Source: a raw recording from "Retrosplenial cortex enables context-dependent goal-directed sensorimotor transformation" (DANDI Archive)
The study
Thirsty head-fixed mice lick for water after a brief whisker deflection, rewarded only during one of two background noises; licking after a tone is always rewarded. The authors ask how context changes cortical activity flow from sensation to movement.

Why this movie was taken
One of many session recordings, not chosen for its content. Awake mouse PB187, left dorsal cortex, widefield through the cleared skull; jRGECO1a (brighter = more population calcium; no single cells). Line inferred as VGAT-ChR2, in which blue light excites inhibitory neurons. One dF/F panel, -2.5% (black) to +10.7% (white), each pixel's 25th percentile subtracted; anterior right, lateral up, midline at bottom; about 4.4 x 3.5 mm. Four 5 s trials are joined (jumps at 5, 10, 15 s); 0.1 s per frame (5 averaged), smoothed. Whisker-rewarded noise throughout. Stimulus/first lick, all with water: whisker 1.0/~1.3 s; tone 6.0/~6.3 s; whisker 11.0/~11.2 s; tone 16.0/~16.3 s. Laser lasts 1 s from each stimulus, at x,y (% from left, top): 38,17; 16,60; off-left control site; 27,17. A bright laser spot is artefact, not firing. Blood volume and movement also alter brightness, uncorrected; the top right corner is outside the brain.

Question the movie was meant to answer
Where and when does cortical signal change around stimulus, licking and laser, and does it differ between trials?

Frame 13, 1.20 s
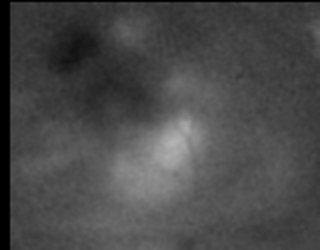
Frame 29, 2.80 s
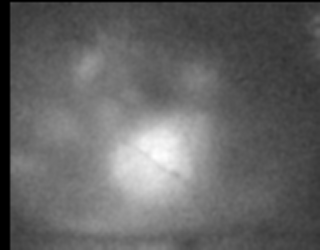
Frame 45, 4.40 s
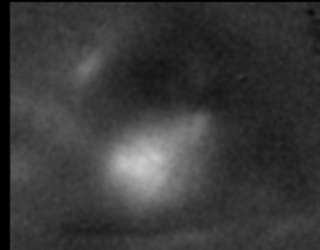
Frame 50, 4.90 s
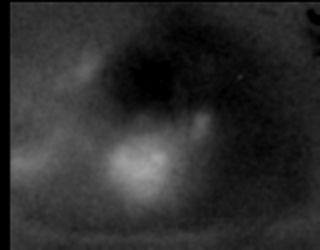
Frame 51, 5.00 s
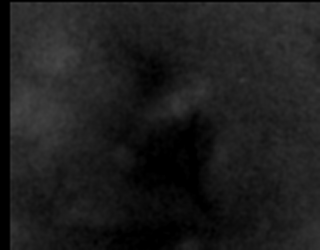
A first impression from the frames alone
Light at three different sites digs its deepest trough at nearly the same posterolateral spot. Seen: with light on lateral cortex (1.1-1.7 s), on probable auditory cortex (16.2-17.0 s) and off to the side (11.3-11.9 s), the minimum falls at nearly the same small posterolateral place. In the first trial this is well behind the visible laser spot. In the second trial the light is at a posterior site and the same place holds a faint bright patch at 6.1 s. Notes 2, 13 and 17 already place the releases at light-off. Inference: the map of suppression may show where ongoing drive is highest, not where light lands. Continuous background noise could keep auditory cortex active, so it has most to lose. Alternatives are especially light-sensitive inhibition there, scattered light hiding the trough under the spot, or movement-related auditory suppression known from other work, which would need to coincide with light-off.

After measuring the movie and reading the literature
Two silencing sites, similar dark spot near auditory cortex
In 2 of 4 trials in one mouse, blue light aimed at two neighbouring sites on the side of the cortex lowered the signal most at almost the same place, about 0.65-0.7 mm from each visible spot; broad silencing with its centre hidden by a light artefact may explain this, but the decisive averages could not be made.

The test that would settle this, averaged troughs by laser site with and without ChR2, cannot be run on these excerpts. The modelling that could be run does not decide.

In these mice blue light excites inhibitory neurons and should darken the cortex around the spot. The first reader saw three light positions dig their deepest dark place at one posterolateral site near auditory cortex, and proposed that the map shows where ongoing drive is highest.

That is clear in two of four trials, in one mouse. In trials 1 and 4 a stable trough sits at 25,21 and 21,25 (% of frame), about 3% deep, about 0.65-0.7 mm from the visible spots, and is gone within about 0.2 s of light-off. Trial 3, with control light, is weak: the minimum begins at the left edge and settles at the site late, and its recovery is within laser-free variation. Nor is the site always deepest: trial 1 has a near-equal trough at 43,35.

The two spots are only about 0.4 mm apart. In both trials the signal runs from bright at the spot, through zero at about 0.2-0.35 mm, to a minimum at about 0.6-0.8 mm, except anteriorly. Broad inhibition with an artefact over its centre and lick activity in front would look like this. With two of three control-light templates such a model places the trough near the observed one. But those templates carry a small dip there themselves, the third misses, and with no-laser templates an inhibition fixed at the site fits better in six of six fits. The spot-centred model under-predicts the depth in twelve of twelve. In its favour, a freely placed centre moved with the light in five of six templates. I hold the ring as most likely, at about even odds.

The source paper reports both ingredients, widespread decreases and a local artefact without ChR2; millimetre spread and rebound are established by recordings. Licking is not the cause: without laser the site brightens on three of three licks.

One point remains. In nine of nine control-light trials in three mice the signal here rose at light-off, eight beyond laser-free ranges, against none of four no-laser events. Yet the rise was not special to this place in one mouse, and the minimum was here in only two of nine. Stray light on ChR2 tissue or vision could contribute; neither is tested.

High auditory drive is untested too: the noise never stops. Four joined single trials could have produced the coincidence by chance; smoothing and averaging could not shift a trough by 0.6 mm.

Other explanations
(a) Light-locked dip not due to the targeted site: stray light on ChR2 tissue, or light seen by the eye (about 25% as main cause, likely contributor). For: in 9 of 9 control-light trials in 3 VGAT mice the ROI rises at light-off, 8 of 9 beyond the same movie's laser-free maximum; at the matched time 0 of 4 no-laser events in PB187 did so by as much (-3.45, -1.38, +0.37, +0.27). Against: the rise is not special to this place. It is in the top 26% of area in 6 of 9 trials but average in the 3 PB185 trials (52-68% of area rises more), and the peak is usually elsewhere; minima are elsewhere in 7 of 9. No leak seen at the left edge. A known retinal effect of laser light raises, not lowers, visual-cortex firing (PMC11543908).
(b) Place-fixed: auditory cortex has most drive to lose (about 15%). For: near atlas auditory cortex (26,18); place-fixed fits win with no-laser templates, 6 of 6. Against: equal second trough in T1, 7 of 9 control minima elsewhere, 0 of 4 other brain-site trials. No silence condition: not testable.
(c) Especially light-sensitive inhibition there: not testable; below 5%.
(d) Lick or movement suppression: the ROI rises 2.6-5.6% at 0.2-0.4 s on 3 of 3 no-laser licks in PB187. Below 5%.
(e) Spontaneous fluctuation: a no-laser catch trial has a dip of -4.4, in visual cortex. Unlikely for T1/T4; open for T3.
(f) Processing: joining, 25th-percentile subtraction and 0.8 px smoothing cannot move a trough defined against each trial's own pre-light baseline by 0.6 mm; joins are at 5, 10, 15 s, away from the light. Five-frame averaging limits timing to 0.1 s. Smoothed minima near -2.1 to -2.3 approach the -2.5 floor, so slight clipping can flatten depth. Excerpting four trials could have produced the coincidence itself: one trial per site. Uncorrected blood volume could add to slow parts (T3).

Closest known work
Nearest: PMC6892606 (opened, passages; Li et al. 2019, eLife): photoinhibition in VGAT-ChR2 and other mice spreads about 1 mm, beyond the light, with rebound at offset. Same: broad suppression, rise at offset. Differs: spike recordings, strongest near the laser centre, nothing on an artefact-masked ring or auditory location.
PMC13313688 (opened, passages; source): same preparation, widespread decreases and local artefact; no trough-versus-spot measure in the text.
PMC11543908 (opened, passages): 473 nm laser in brain drives contralateral visual cortex without opsin; same: off-target effect of light; differs: increased firing, spike recordings.
PMC8457825 and PMC4686123: not opened, abstract openings only (off-target effects of inactivation; retinal activation).
Left as new: only the single-trial detail that two neighbouring sites gave troughs 0.23 mm apart, displaced about 0.65-0.7 mm from the visible spot.

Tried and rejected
Lick suppression as the cause: rejected. Subtracting a control trial: inconsistent, T1 minus main T3 at 49,33, T1 minus PB187 control whisker at 26,21, T4 at 42,31 or 20,24. Spot-centred against place-fixed model, 12 fits each: spot-centred better in 5 of 12, place-fixed in 7 of 12, result set by the template; undecided. Model without a light term: R2 0.31-0.73. Bright leak of control light at the left edge: none clear. tdTomato movie as a null: mostly unusable. Literature searches for a common trough, or a trough displaced from the laser, in widefield imaging: no match; word-based, openly licensed papers only.

